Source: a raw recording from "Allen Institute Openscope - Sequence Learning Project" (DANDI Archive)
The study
Awake head-fixed mice on a running wheel passively watch three 2 s natural movie clips (A, B, C) while two-photon microscopy images four visual cortical areas at two depths each. Sessions in random order precede and follow training on repeated A-B-C. The collection was made to ask whether cortical neurons come to predict a learned sequence, and whether this is common to several areas.

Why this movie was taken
It is one excerpt of many, not chosen for what it shows, from the random-order part of a training session, 53 min in, after 500 A-B-C repeats (one earlier training session). Male mouse 703100, 136 days, Cux2-CreERT2;Camk2a-tTA;Ai93: GCaMP6f in upper-layer excitatory neurons brightens when a cell fires. Lateromedial area (LM), 273 µm deep, single plane. Left: fluorescence. Right: dF/F against each pixel's clip median, black 0% to white +54%, so steady signals and decreases do not show; flickering speckle is noise. 161 frames, about 0.37 s apart (4 raw frames averaged), 0-59.58 s; 1.16 µm per pixel. Motion-corrected, smoothed. Stimuli change every 2 s from 0.8 s; grey screen starts at 16.8, 20.8, 28.8, 30.8, 34.8, 48.9, 54.9 and 58.9 s. Mean running speed per 3 s is 13-26 cm/s.

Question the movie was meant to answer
Which parts of the field change in brightness, when, and do the changes bear any relation to the clips, grey screen or running?

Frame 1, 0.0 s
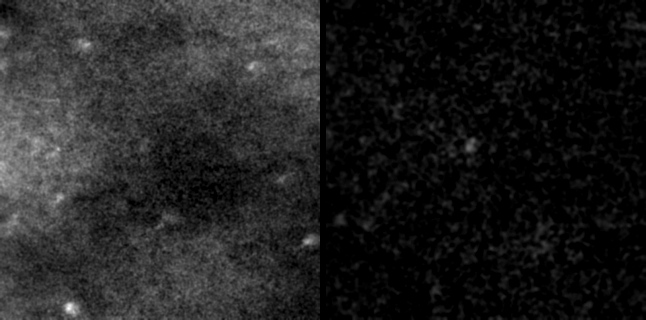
The tissue is the lateromedial area, a higher visual area that receives input from primary visual cortex. At 273 µm the plane probably lies in deep layer 2/3 or near layer 4. Its Cux2-lineage excitatory neurons carry GCaMP6f: spikes open voltage-gated calcium channels, calcium binds the sensor, and fluorescence rises within tens to hundreds of milliseconds, then decays over several hundred more. Each 0.37 s frame therefore sums recent spiking, and in this mouse line single spikes are often missed (PMC8060029). Upper-layer pyramidal cells usually fire sparsely, and locomotion and arousal can change their gain. Here the clips come in random order after 500 A-B-C repeats, so responses could reflect clip content, violated expectation, grey screen or running. The stimulus record says which clip plays when (clip C now, clip A from 0.8 s), so a cell that returns at the same moment of the same clip can be recognised, although a minute holds only a few repeats of each.

At this moment the network is mostly quiet relative to its own median. A handful of compact, soma-like bodies stand out against diffuse neuropil, yet most are dark in dF/F, so their brightness is steady and may reflect high resting calcium or strong expression rather than a current burst. One cell near the centre is modestly above its median, probably from recent spikes, 1.2 s into clip C, with a fainter patch near the lower left edge. The dim central zone is probably shadowed by overlying vessels, so silence there is weak evidence of inactivity.

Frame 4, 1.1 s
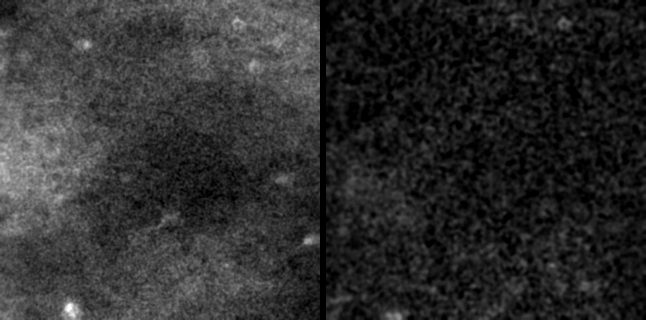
The neuropil has just become more active over a wide area, about 0.3 s after clip A starts at 0.8 s. A faint, diffuse dF/F rise appears at 1.1 s, strongest on the left and lower left. It has no cell outline, so it probably sums calcium in many labelled dendrites and axons plus out-of-focus somata, as expected if visual input drives the population. The delay fits a visual response plus GCaMP6f rise time, but one frame cannot exclude arousal, running or slight axial brain movement; recurrence at later changes would be the test.

Single cells act on their own schedules. The central cell fades by 0.7 s, and a cell at the left edge peaks at 0.4 s then declines, both before or at the change. A ring-shaped soma near the upper right newly brightens at 1.1 s; the ring fits GCaMP excluded from the nucleus. A body touching the bright lower-left soma brightens at 0.7 s, at the very end of clip C. Its centre lies about 9 µm from that of the soma while the field as a whole stays in register, so it is probably a separate, partly overlapping cell or process rather than the soma moving.

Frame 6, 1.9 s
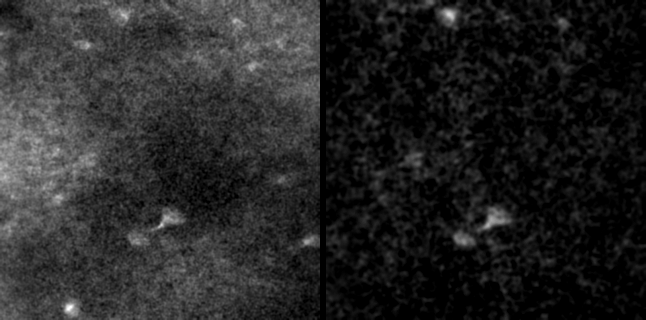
Individual neurons now fire one after another within clip A, while the broad neuropil rise seen at 1.1 s subsides gradually: it is still clearly raised at 1.5 s and less so at 1.9 s. This fits a population response to clip onset whose calcium then clears, rather than drive held through the clip, though arousal or axial movement remains possible.

The ring-shaped soma near the upper right peaks at 1.5 s, about 0.7 s after the change, and is nearly back to baseline at 1.9 s. This probably reflects a short spike burst followed by calcium clearance and GCaMP6f unbinding. Below the dim centre, one soma starts rising at 1.5 s and strengthens by 1.9 s, when its neighbour brightens too, together with a tapering process that is probably a proximal dendrite. Another soma near the top appears weakly at 1.5 s and is bright at 1.9 s.

Such staggering would fit neurons tuned to different moments of the clip, but spontaneous firing or running could also produce it. The neighbours' near-coincidence suggests shared input at most, not a connection.

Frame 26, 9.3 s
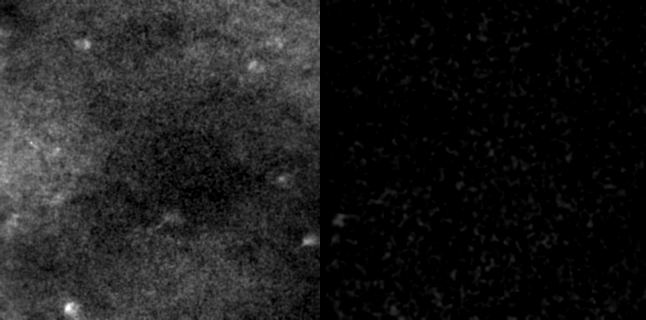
The network settles back into sparse activity, with single neurons brightening briefly and returning to baseline. Both neurons below the dim centre have declined by 3.0 s, one already near baseline while the cell with the dendrite-like process lingers, probably because it fired more or longer. A ring-shaped soma at upper right is bright at 3.0-3.4 s and gone by 4.5 s. It lies below the ring seen at 1.5 s, so it is a different cell.

The bright lower-left soma produces the strongest event of this stretch. It flashes at 5.2 s, then saturates dF/F at 7.1-7.4 s, about 0.3 s into the third of four consecutive B clips, and decays through 8.2 s to near baseline by 9.3 s. The signal is centred on the cell body and lasts over a second, as expected after a sizeable spike burst. It does not recur with the other B clips. The cell at the left edge also fires strongly at 8.9 s and has almost cleared by 9.3 s.

The neuropil falls to a trough at 2.6 s, late in clip A, then rises within each of the next three B clips, peaking near 4.1, 6.0 and 7.8 s. These peaks come 1.0-1.3 s after onset, much later than the 0.3 s rise under clip A, so the population may follow each clip's content with its own time course rather than respond equally to every change. The fourth B clip has not raised it by 9.3 s.

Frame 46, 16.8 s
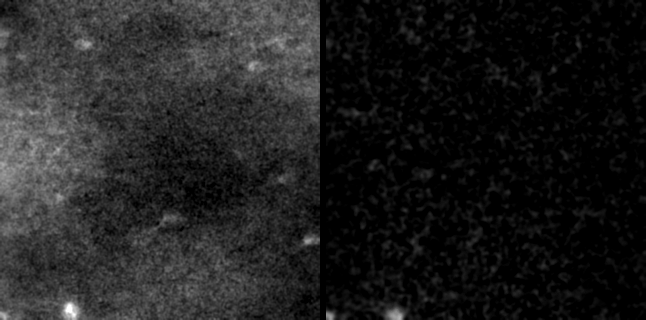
The network stays sparse through the clips from 9.3 to 14.2 s, with no sustained somatic burst. A flattened body on the left then brightens at 14.5-14.9 s, and clip C, from 14.8 s, brings in a small set of cells. At 15.6 s, about 0.8 s into C, a neuron at the upper left edge brightens strongly while a soma at the upper right rises only weakly. The central cell follows weakly at 16.0 s, 1.2 s into C, the same point of the clip at which it was active at 0.0 s. All three are near baseline by 16.8 s, so these are brief transients, probably short spike bursts followed by calcium clearance. The return of the central cell hints at tuning to a moment of clip C, but two events could be chance.

A body in the lower left corner peaks at 16.4 s and is already falling at 16.8 s. The structure that overlaps the lower edge of the bright soma rises at 16.8 s, just as C ends, as it did at 0.7 s. The soma does not brighten and the field does not shift, which favours a separate active cell over tissue movement. The grey screen is only just starting, too recently for GCaMP6f to report a response to it.

The neuropil gives only a slight rise after clip A at 10.8 s, sinks to a trough near 13 s and recovers by 14.2 s. Its response to a clip therefore varies between repeats.

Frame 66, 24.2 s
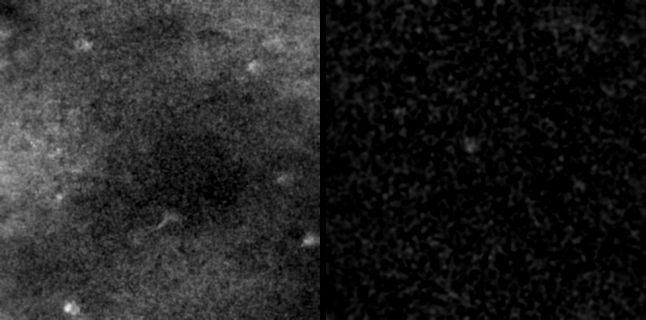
A single thin, beaded neurite on the left becomes active late in each of two grey periods while the surrounding cells stay mostly quiet. It first appears at 17.9 s, about 1.1 s into grey, lights along its length at 18.2-18.6 s and fades once clip C starts. It returns at 22.3 s, 1.5 s into the next grey and still before any clip, is bright at 22.7-23.1 s and has gone by 24.2 s under clip C. Both events therefore begin in grey, and the light seen at 23.1 s is a burst carried over from it. No soma brightens with it, so it probably belongs to a cell outside this plane. It could be a dendrite (back-propagating spikes or a local dendritic event) or a varicose axon.

The neuropil does the opposite. It drops soon after each grey onset to its deepest levels so far, at 17.9 s and 21.6-22.3 s, and recovers under clips, which fits reduced visual drive; earlier lows during clips were shallower.

The central cell repeats at 20.1 and 24.2 s, in each case 1.3-1.4 s into clip C, as it did in earlier C clips, so a preference for that moment of C is now likely. The body overlapping the bright lower-left soma again lights as C ends, at 20.9 s. A speck near the centre flashes at 17.1 and 21.2 s, just after both grey onsets. A soma near the top is briefly active at 19.4 s, and the lower-left corner body at 20.5 and 21.6 s.

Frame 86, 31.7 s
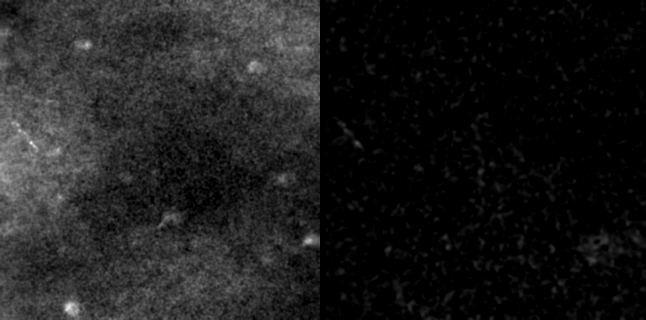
One neuron in the upper left fires the strongest burst so far. It is quiet at 25.3 s, saturates the dF/F scale at 26.4-26.8 s, is weak by 27.9 s and nearly at baseline by 29.0 s. Its dendrites light with it, one branching away toward the centre, probably because back-propagating spikes opened dendritic calcium channels. The burst begins about 1.6 s into clip A, perhaps tuned to its content, but the cell was silent in the two earlier A clips, so it is at best an unreliable response.

The ring-shaped soma near the upper right, active early in clip A at 1.5 s, is active again at 25.3-25.7 s, 0.5-0.9 s into the third A. The neuropil also peaks early in this clip, at 24.9 s, and then sinks before the clip ends, as it did in the first A.

Activity continues without clips. From 29.4 s, 0.6 s into grey, a soma and surrounding processes at lower right rise diffusely, peak at 30.2 s and fade slowly to 31.7 s. The beaded neurite lights along its length at 30.5-31.3 s, beginning 1.7 s into grey, and is fading at 31.7 s. All three of its events have now begun late in a grey period, after different clips, so a link to grey is likely. The neuropil stays low through grey. Its dip at 26.8 s shows that low drive late in a clip can look similar, but the sustained lows belong to grey.

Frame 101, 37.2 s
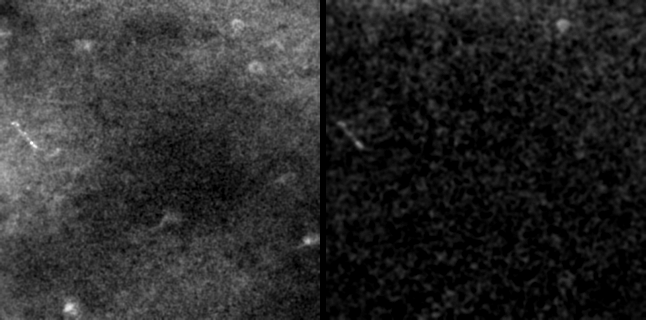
The neuropil follows the screen: diffuse dF/F is low in grey at 31.7, 35.4 and 36.5 s and higher during clips at 33.5, 34.3 and 37.2 s, the last about 0.4 s after clip A starts. This supports visual drive, though arousal could contribute.

The lower-right neuron group fires again within the second of two consecutive grey periods. It rebrightens at 32.0 s, peaks at 32.4 s, 1.6 s into that grey, and fades slowly until about 35.4 s under clip B and the following grey. Its rise therefore began without a clip, so it is probably spontaneous, state-related or a grey response. Processes light beside it, and the slow fade suggests a large burst or continued firing. The lower of the upper-right rings, last seen at 3.0 s, is weakly active with it.

The beaded neurite does not repeat in that second grey period; it is dark from 32.0 s. It brightens again at 36.5 s, 1.7 s into the next grey, peaks at 36.9 s and is still lit at 37.2 s. Four events have now begun late in grey and none in a clip. The missing one suggests it may depend on a clip having just ended rather than on grey itself.

A soma at the upper left edge peaks at 33.9 s and is fading at 34.3 s. The ring-shaped cell near the upper right lights at 37.2 s, its third appearance in the first second of clip A, so it probably responds to something early in that clip.

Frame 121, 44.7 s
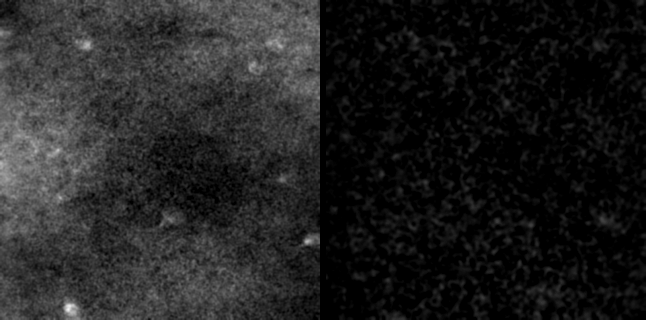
Under continuous clips, sparse firing passes to a different small set of neurons at almost every moment, with three strong bursts. At 38.0-38.4 s, 1.1-1.5 s into clip A, a soma at the lower left edge and a body below the dim centre rise together. At 39.5 s, 0.6 s into clip C, a neuron at the upper left edge saturates dF/F and fine processes radiate from it, probably its dendrites invaded by spikes; they dim within about a second while the soma stays bright until 41.0 s and is faint at 42.1 s. A soma near the bottom fires from 41.3 s, with a process, peaks at 41.7 s and is fading at 42.5 s. An upper-right neuron starts at 43.2 s, saturates with its dendrites at 43.6 s and is at baseline by 44.7 s, so its firing probably stopped sooner.

The upper-right neuron fires 0.7 s into clip C, and the same soma rose weakly at 15.6 s, also about 0.8 s into C, so it probably prefers that moment with a very variable gain. The central cell again marks clip C, at 40.2 and 44.3 s, 1.3-1.4 s after onset. It has now done so after B, after grey and after A, which fits tuning to clip content better than a signal of a surprising order.

The neuropil falls after the onset of clip A to about its median by 38.4 s, and fluctuates through the clips without reaching the lows of grey. The beaded neurite is not active from 38.4 s, consistent with its link to grey.

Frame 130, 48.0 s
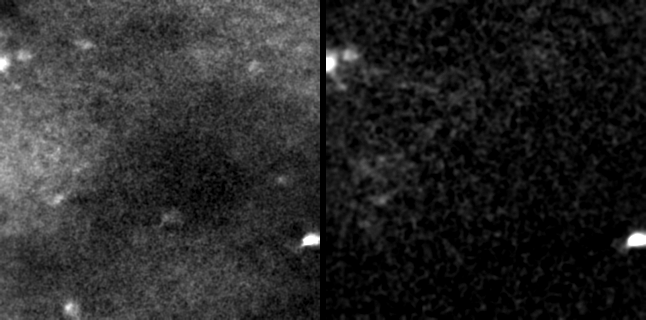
Strong firing passes between two neurons at opposite edges of the field. After weak somatic activity at 45.4-46.2 s, a neuron at the upper left edge, quiet at 46.5 s, saturates dF/F at 46.9 s. It lies about 40 µm from the edge neuron that fired at 39.5 s and is a different cell. Branched proximal processes light with it, and a thin process shines toward the centre, as expected if spikes back-propagated into its dendrites. This coincides with the clip change, so the burst probably began late in the preceding clip. The dendrites dim by 47.7 s, but the soma rebrightens at 48.0 s with a small neighbouring body, suggesting renewed firing, though an axial shift could contribute.

The right-edge neuron is faint at 46.9 s and saturated at 47.3 s with dendrites radiating from it, then stays saturated to 48.0 s. Its firing follows the start of clip B and may be clip-driven, but it did not burst in the earlier B clips.

A short neurite segment on the left lights at 46.9 s under clips. It lies apart from the beaded neurite, which is dark, so it does not weaken the grey link. A left-sided soma is active at 46.2 s and another at 47.7 s, 1.3 and 0.8 s into their B clips. Left-sided neuropil rises at 48.0 s, 1.1 s into clip B, close to the delay it showed in earlier B clips.

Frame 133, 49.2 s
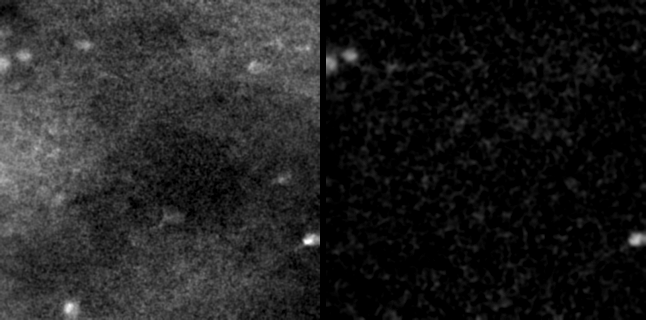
The two strongly active edge neurons are clearing calcium as their bursts end. The upper-left neuron has begun to fall by 48.4 s, before grey at 48.9 s, so loss of the clip cannot have started its decline. The right-edge neuron stays saturated at its core to 48.8 s while its surrounding halo shrinks, and it drops clearly only at 49.2 s, still well above baseline. That is slow for GCaMP6f after a few spikes, so it probably fired a large burst or kept firing at a lower rate. The upper-left neuron shows a slight hold at 48.8 s, while the small body beside it stays lit at 49.2 s. It is therefore probably a separate cell rather than part of its neighbour.

A faint cell or process left of the centre is active at 48.4-48.8 s only, a weak transient. Left-sided neuropil peaks in a diffuse patch at 48.4 s but has mostly faded by 48.8 s. At 49.2 s, 0.3 s into grey, the neuropil is back at about its median and has not yet shown a grey low, so this frame says little about lost visual drive.

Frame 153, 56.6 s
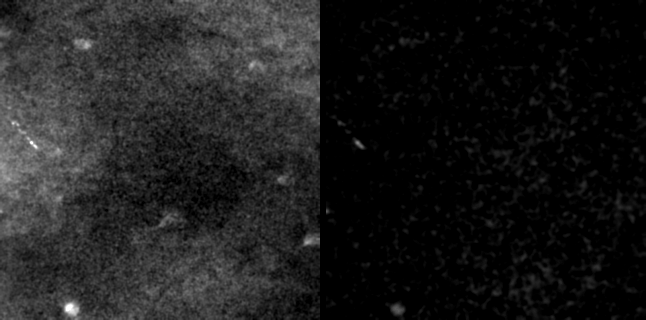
The bright lower-left neuron fires the largest burst of the movie during grey. It is quiet at 49.2 s and saturated at 50.3 s, so the burst began before clips return at about 50.9 s, making it spontaneous, state-related or a grey response. Dendrites radiate from the soma, and long thin processes cross more than half the field, probably as back-propagating spikes opened their calcium channels. They are dark by 51.8 s, while the soma stays saturated until about 52.9 s and is only faint by 55.5-56.6 s. Thin processes probably clear calcium faster, though continued somatic firing could contribute.

The lower-right group rises in grey again, fading by 54.0 s. The beaded neurite lights at 50.3, 55.5 and 56.6 s, all in grey, and is dark in dF/F at 51.8-54.0 s under clips, strengthening its grey link. Diffuse neuropil does the reverse, lower in grey and higher during clips, which again supports visual drive, although running or arousal is not excluded.

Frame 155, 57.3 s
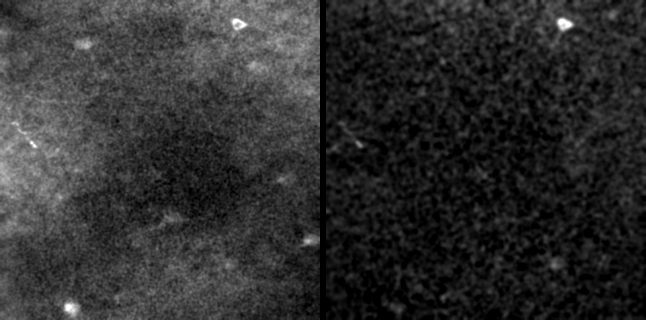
A pyramidal neuron near the top right fires a strong burst just as clip A starts at about 56.9 s. It is indistinguishable from background at 57.0 s and saturates dF/F at 57.3 s, so calcium rose within one sampling step. The tapered soma has a dark nucleus, and a faint process below it is probably a proximal dendrite. It is the same cell as the ring seen at 1.5, 25.3 and 37.2 s, so it has now fired in the first second of four of the five A clips and not at the start of other clips. With a delay of roughly 0.4 s here, this fits a response to an early feature of clip A; its silence after the A at 10.8 s shows that the response varies. A soma at lower right brightens only weakly.

Diffuse neuropil rises by 57.0 s and reaches its highest level of the movie at 57.3 s, again at the start of clip A. The first step comes early, about 0.1 s into the clip, although a frame sums 0.37 s of activity; arousal may contribute.

The beaded neurite peaks at 57.0 s and dims by 57.3 s, opposite to the neuropil. This fits firing during grey that stops when clips return, with lingering calcium. The lower-left soma is now almost at baseline.

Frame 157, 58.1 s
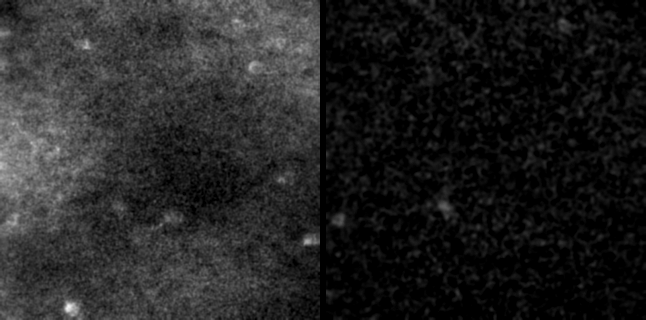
The clip-onset activity collapses while clip A is still running, so the network's response here is transient rather than sustained. The top-right pyramidal neuron falls from dF/F saturation at 57.3 s to about half at 57.7 s and near baseline at 58.1 s. This is close to GCaMP6f's own decay, so firing probably stopped soon after 57.3 s. Its dark nucleus and the faint process below it are no longer distinct.

Diffuse neuropil drops at 57.7 s and again at 58.1 s, well before grey at 58.9 s. That fits a brief visual onset response or an arousal transient, and argues against drive sustained throughout this clip.

The beaded neurite is reduced to a faint trace at 57.7 s and gone by 58.1 s, again silent under clips, consistent with its grey link. Weak activity passes to other cells: a left-sided body at 57.7 s, then one below and left of the dim centre and another near the left edge at 58.1 s. The last two also rose together at 38.0 s, at the same 1.1-1.2 s into clip A. They did not do so in the other three A clips, and these two A clips were the ones that followed grey. The pair could therefore respond to a moment of clip A with a gain set by what came before, but two events are few.

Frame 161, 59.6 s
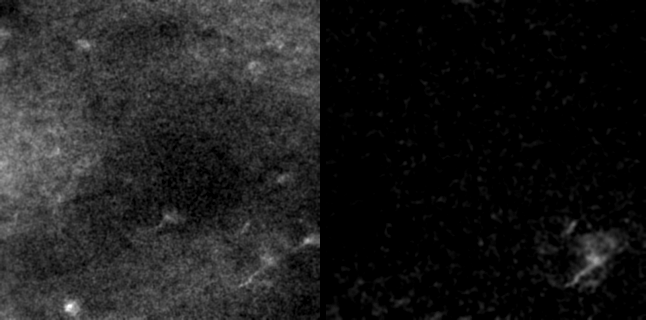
The lower-right group of neurons and processes switches on again as the clips give way to grey. It is silent through 58.8 s, rises diffusely at 59.2 s (0.3 s into grey) and is strong by 59.6 s, when a thin process leading into a soma-like body and a separate short segment stand out. The surrounding haze is probably out-of-focus dendrites and somata. Its earlier rises all began in grey too, which strengthens a link to grey, perhaps a response to clip offset. However, its delay into grey has varied from about 0.3 to over 1 s, and it stayed silent in four of the eight grey periods, so a state-related or spontaneous cause remains possible.

The left-edge cell brightens further at 58.5 s and is gone by 58.8 s, while its weak companion near the dim centre has already faded. Diffuse neuropil reaches a low by 58.8 s, before grey, so loss of the clip did not start that fall; it also sank late in most earlier A clips, so this probably belongs to the clip's own time course. The beaded neurite stays dark, but 0.7 s of grey is too short to count against its link.

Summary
Upper-layer excitatory neurons of LM fire sparsely, and GCaMP6f reports each burst as a calcium rise that clears within about one to several seconds. Most somata stay near baseline while activity passes among small, changing sets of cells. Strong bursts occur in the bright lower-left neuron (7.1-7.4 s, and 49.9 s with saturation to about 53 s), an upper-left neuron (26.4-26.8 s), two different upper-left edge neurons (39.5 and 46.9 s), an upper-right neuron (43.6 s), a right-edge neuron (47.3-48.8 s) and a top-right pyramidal neuron (1.5 and 57.3 s). In several, processes light with the soma, probably because back-propagating spikes open dendritic calcium channels. A beaded neurite on the left becomes active late in grey (from 17.9, 22.3, 30.5, 36.5, 50.3 and 55.1 s). A lower-right group rises from 29.4, 32.0, about 50 and 59.2 s, always in grey. Diffuse neuropil, probably summed dendrites, axons and out-of-focus cells, is lowest in grey and rises during clips.

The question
Largely yes. The neuropil falls after every grey onset that follows a clip, usually reaching its minimum 1.0-1.5 s later, and its deepest lows are in grey. Under clips its time course differs: A tends to raise it within about 0.4 s and let it sink before the clip ends, B raises it near 1.0-1.3 s. Bright tissue falls more than dim tissue, so stray screen light alone does not explain this. The same mouse shows a similar grey fall in LM a week later but not in the anteromedial area on this day.

Some cells mark particular clip moments. The central cell is active 1.2-1.4 s into all six C clips; the top-right pyramidal cell in the first second of four of five A clips (1.5, 25.3, 37.2, 57.3 s); a body overlapping the lower-left soma near the end of five of six C clips, weakly if at all in the sixth. The neurite begins in six of seven complete grey periods and in no clip. Most large single bursts do not repeat and could be chance. Mean running, steady in this minute, does not follow the neuropil in 3 s averages; faster running effects and arousal cannot be judged. Sequence learning cannot be tested with so few repeats and no untrained comparison.

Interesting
1. The beaded neurite starts 1.1-1.7 s into five grey periods and 0.2 s into a sixth, after B or C alike, but not in the second of two consecutive greys. It could be an axon or dendrite of a neuron with a delayed clip-offset response, or one signalling an omitted clip, although in a spiking study of a go/no-go image task visual cortical neurons ramped through omissions rather than responding to them (PMC12094227). The timing link is secure; its meaning is not. Many greys of different length, expected and unexpected, with volumetric tracing to the soma, would test this.

2. Central, top-right and lower-left cells return at fixed moments of one clip. The central cell does so after B, grey and A, so content tuning explains it better than order or surprise. Movie-selective firing was found in nearly all visual neurons elsewhere (PMC10619982). I am fairly sure of the locking, with five or six repeats each. Recording the same cells before training, and with frames of the clip shuffled, would separate content from learned sequence.

3. After the lower-left burst at 49.9 s, its long processes have mostly dimmed by 51.0 s while the soma stays saturated until about 53 s. Thin processes may clear calcium faster, or somatic firing may continue without filling them. The difference is clear, but rests on one event, and display saturation hides the soma's time course. Faster imaging with simultaneous electrical recording would separate these.

